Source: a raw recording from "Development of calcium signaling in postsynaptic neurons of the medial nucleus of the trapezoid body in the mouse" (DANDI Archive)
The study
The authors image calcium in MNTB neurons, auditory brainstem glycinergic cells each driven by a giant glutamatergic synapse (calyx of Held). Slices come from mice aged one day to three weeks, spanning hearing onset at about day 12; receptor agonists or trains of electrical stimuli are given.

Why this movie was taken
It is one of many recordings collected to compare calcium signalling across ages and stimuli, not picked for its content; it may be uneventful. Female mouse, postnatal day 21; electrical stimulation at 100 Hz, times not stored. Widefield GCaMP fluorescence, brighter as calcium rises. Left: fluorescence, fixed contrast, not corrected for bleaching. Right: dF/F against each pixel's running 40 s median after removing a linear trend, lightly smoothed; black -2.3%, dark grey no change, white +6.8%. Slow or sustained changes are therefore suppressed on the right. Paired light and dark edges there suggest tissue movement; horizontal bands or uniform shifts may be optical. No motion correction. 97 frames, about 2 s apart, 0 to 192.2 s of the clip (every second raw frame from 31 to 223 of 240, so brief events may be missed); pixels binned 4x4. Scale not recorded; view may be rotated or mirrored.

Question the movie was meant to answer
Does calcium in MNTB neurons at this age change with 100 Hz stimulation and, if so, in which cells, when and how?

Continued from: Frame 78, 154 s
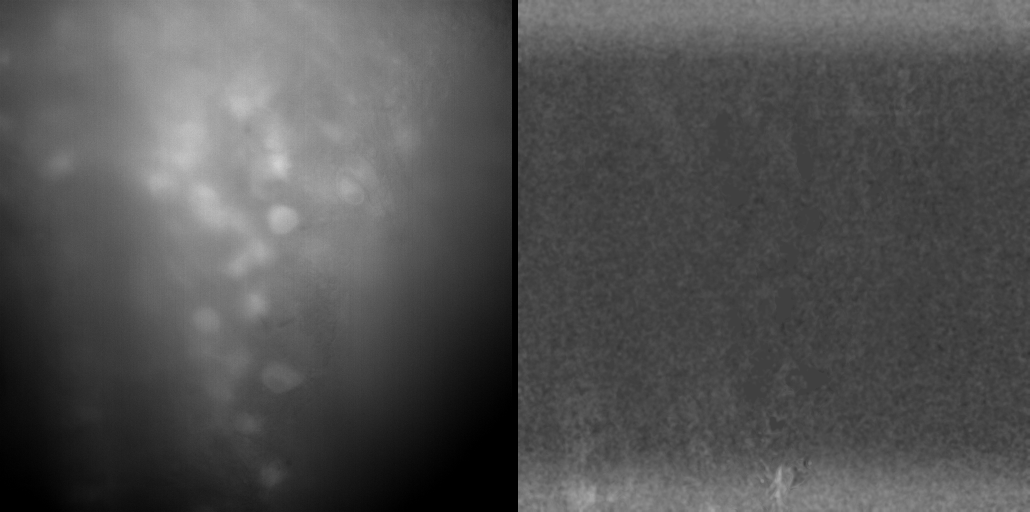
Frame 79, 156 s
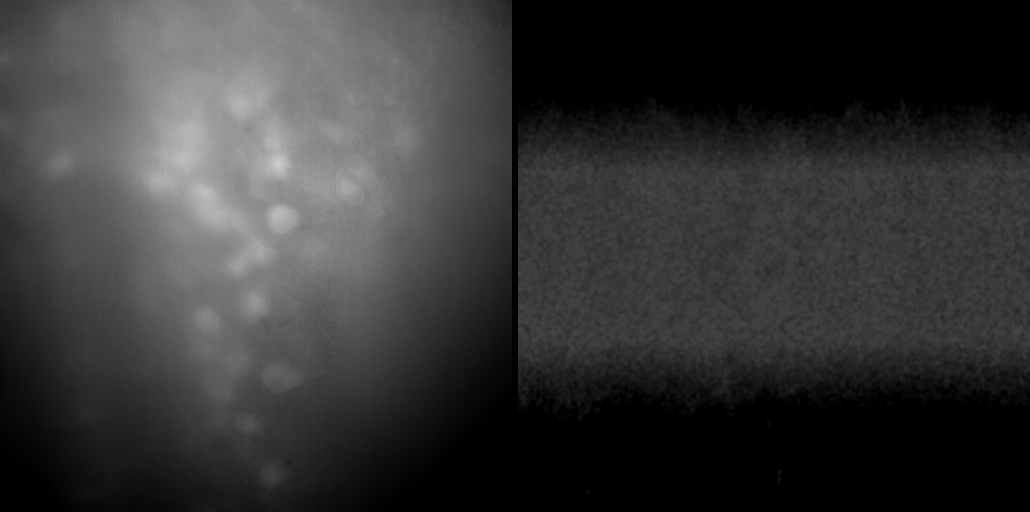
The MNTB neurons show no calcium response at 156 s. Within one sampled interval both margins fall at least 2.3% below baseline, the display's floor, and the loss reaches farther inward than just before, taking in the uppermost soma and the lower neurons. It crosses cells and neuropil alike along nearly straight borders. A synchronized fall in calcium, or GCaMP quenching by acidification, should follow cells or spread through tissue, so this is most likely a larger version of the illumination or readout fault.

The somata in the middle band, including the brightest and the round cell below it, stay close to baseline and none stands out from the surrounding tissue. They argue against a large response at this moment; a weak rise in the lower cells could be buried below the display floor. The lowest soma keeps only a thin trace of its edge sliver and the cells have barely moved, consistent with residual displacement.

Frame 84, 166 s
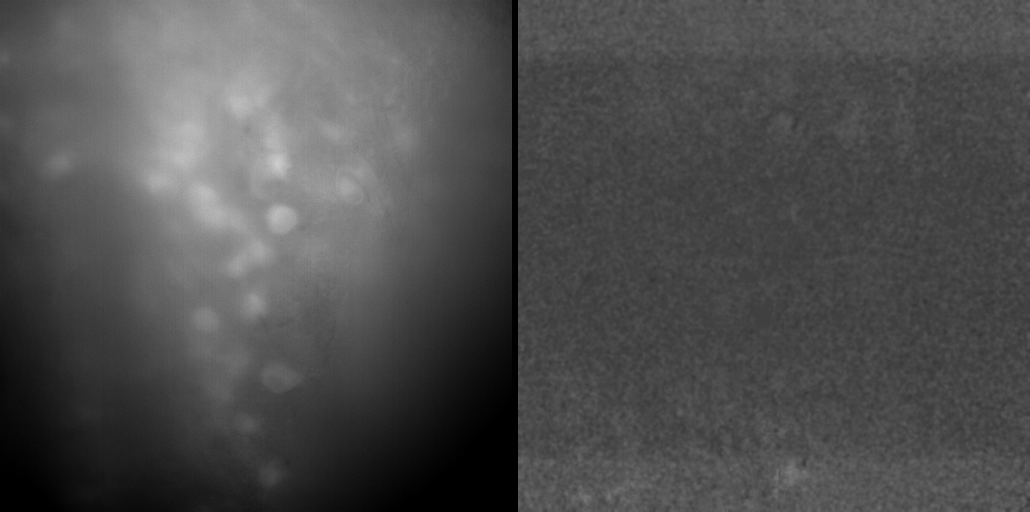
The MNTB neurons still show no convincing calcium response through 166 s. The marginal loss reverses by 158 s, returns weakly at 160 s and is gone by 162 s, too fast and too straight across cells and neuropil to be calcium recovery. With the lower margin visible again, no neuron there shows a large response left over from 156 s.

The lowest soma carries light streaks at 158 and 160 s, is faint at 162 s, then shows a small compact lift at 164 and 166 s. Followed as it drifts, the cell strays by only about 0.2% of local brightness at most, close to its noise, so this is not a calcium transient that can be trusted; the dark flank at 164 s points to slight displacement. Similar streaks at 158 to 160 s cross dim tissue with no clear soma, suggesting a shared tissue or baseline effect rather than synaptic drive.

Some upper cells gain faint edges at 166 s, while the central somata stay flat.

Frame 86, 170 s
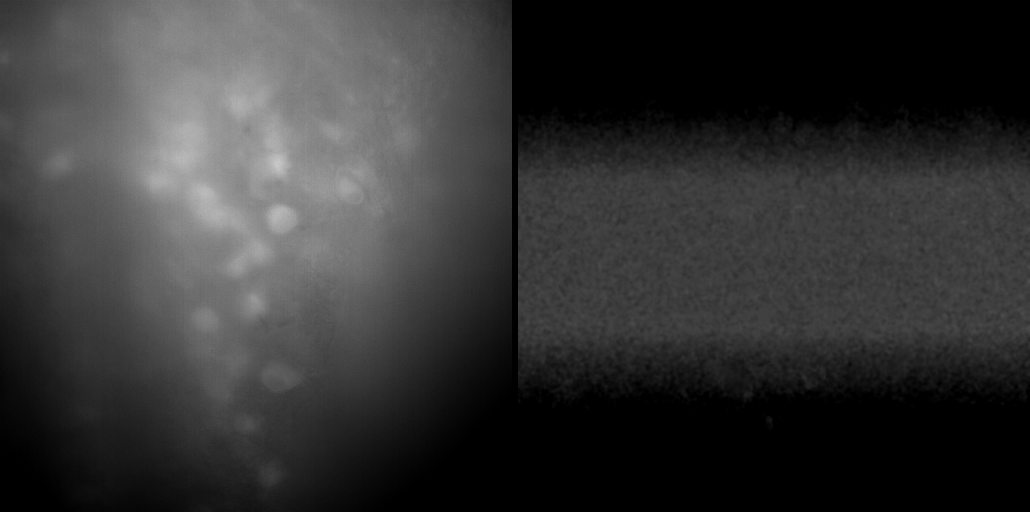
The MNTB neurons show no convincing calcium response at 168 to 170 s. Cells and neuropil toward both margins drop at least 2.3% below baseline within one sampled interval, and by 170 s the loss reaches farther toward the middle than at 156 s, up to the brightest soma. Its nearly straight borders again ignore tissue structure, so this is another illumination or readout fault rather than calcium clearance or cell failure. The round cell and its neighbours between the borders stay flat, arguing against a large response there.

At 168 s the lowest soma and the small neuron above it stand out slightly from the dark margin; by 170 s only a speck over the small neuron remains. Measured against their immediate surroundings, which share the optical loss, both cells stay within about 0.2% of their slow trends. Residual displacement and grain explain the traces better than calcium entry.

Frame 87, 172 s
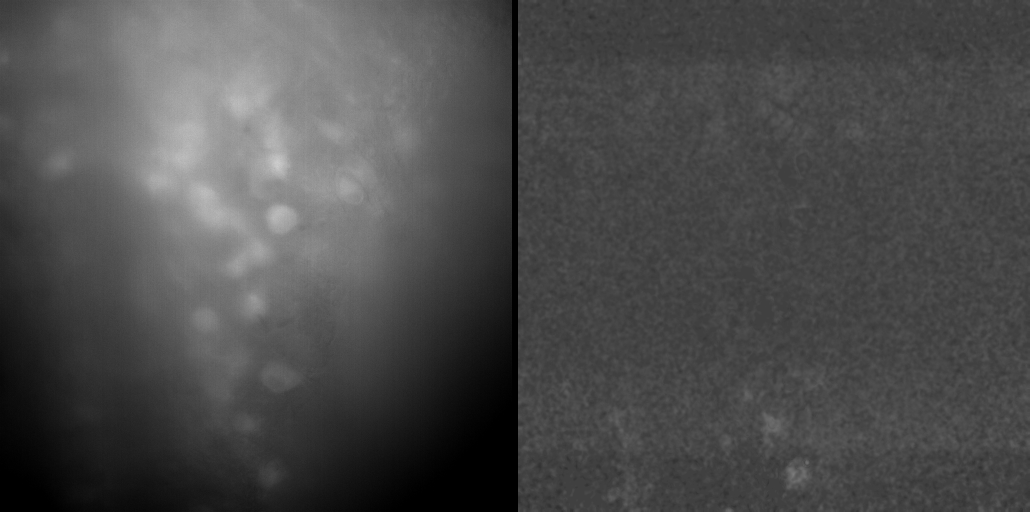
The MNTB neurons still show no convincing calcium response at 172 s. The marginal loss disappears within one sampled interval across cells and neuropil alike, so it was not calcium recovery. With it gone, the lowest soma and the small neuron above it carry compact lifts in dF/F, but neither has become brighter relative to its immediate surroundings; both sit slightly below their slow trends, within noise. The lifts therefore reflect a low baseline and slight displacement rather than calcium entry.

Their placement agrees: the lifts sit toward the same side of each cell, a larger neighbour has a faint lift on that side too, and weak patches appear in dim tissue without clear somata. The central somata stay flat, arguing against broad recruitment at this moment.

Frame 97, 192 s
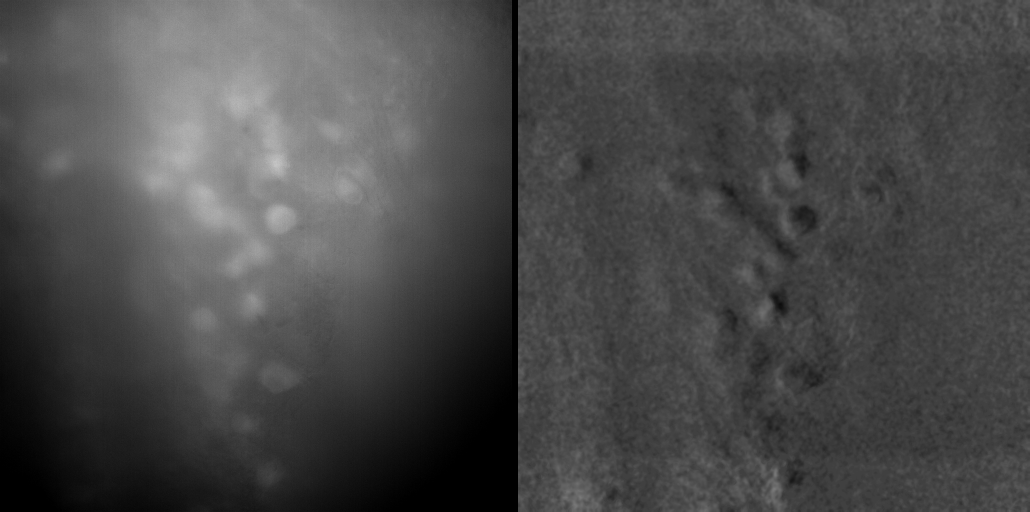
The MNTB neurons show no convincing calcium response through 192 s, while the slice goes on creeping toward its earlier position at nearly the pace of the preceding half minute. From 178 s, soma after soma gains a dark flank on one side and a light one on the opposite side, and by 192 s even the isolated soma carries the pair. The movement has not restarted; the running median loses its later frames as the recording ends, lags behind, and makes steady drift look like a new event. The somata sit very slightly toward their light sides, and neuropil develops similar streaks; synaptic drive should lift individual somata.

The round cell darkens across much of its disc, but relative to its surroundings it dims only by a few percent, so a small calcium fall or focus change is possible and neither is established. The lowest soma's lift fades by 182 s and becomes a dark patch with a light neighbour, which fits displacement.

The marginal loss at 174 to 176 s reverses by 178 s across cells and neuropil alike, again optical. Weak or brief responses remain possible.

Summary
MNTB principal neurons normally turn each calyx of Held input into a spike; calcium enters mainly through AMPA and NMDA receptors and secondarily through voltage-gated channels (PMC3289649), then buffers, pumps and exchangers clear it. Here at least five of the GCaMP-bright somata brightened slowly and one after another before 70 s, probably from rising resting calcium. The isolated soma and the round cell each gained about half in brightness over their surroundings, mostly between 16 and 50 s; a flank soma rose with them, an upper-left soma followed, and a cell in the left chain rose between about 46 and 68 s. Neighbours stayed level or faded, and outlines did not change. Between 90 and 96 s the slice jolted by about two thirds of a soma's width, another depth came into focus, and fluorescence rose by 1 to 4% across cells and dim tissue, fading over roughly 8 s. The slice then crept back without stopping. Marginal swings across cells and neuropil alike, strong from 28 s, are probably an illumination or readout fault. No soma showed a convincing fast transient.

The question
Calcium probably does change in individual neurons, but the clear changes come early, are slow and staggered, and look spontaneous or damage-related rather than evoked. The likeliest train time is near 90 s: two other 100 Hz recordings, from animals aged P7 and P21, jump and brighten at the same point, though two others do not jump then. If so, the only candidate response is the diffuse brightening at 92 to 100 s, which tissue bulging or focus could also cause. No single soma could be shown to respond then, because focus changed at the same moment. From 120 s, eight cells followed as they drifted, including the lowest soma and the small neuron above it, stayed within about 0.2% of local brightness of smooth courses. Sampling every 2 s could miss brief responses.

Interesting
1. The staggered slow rises were nearly invisible in dF/F, because the running median follows them. GCaMP fills the round cell almost evenly, whereas a cell to its side looks ring-like at 156 and 192 s. In injured cortical slices, calcium-loaded neurons become GCaMP-filled, nucleus included, and do not join evoked activity (PMC11232372), so calcium loading after slicing is a fair guess here. A fixed baseline, with propidium iodide and nuclear dye, would test it.

2. The labelled somata taper into a narrow chain, clearest at 94 s and still visible at 192 s. This could follow MNTB architecture or incoming fibres, or merely patchy expression. The pattern is clear at this depth; its meaning is uncertain. Neuronal and calyx staining with known slice orientation would separate these.

3. The jolt's shared timing across recordings suggests a protocol event, but its mechanism is a guess: electrode movement, stimulus-linked swelling or handling. Logged stimulus times, and trains repeated with glutamate receptors or sodium channels blocked, would show whether the jolt and the diffuse brightening need neural activity.

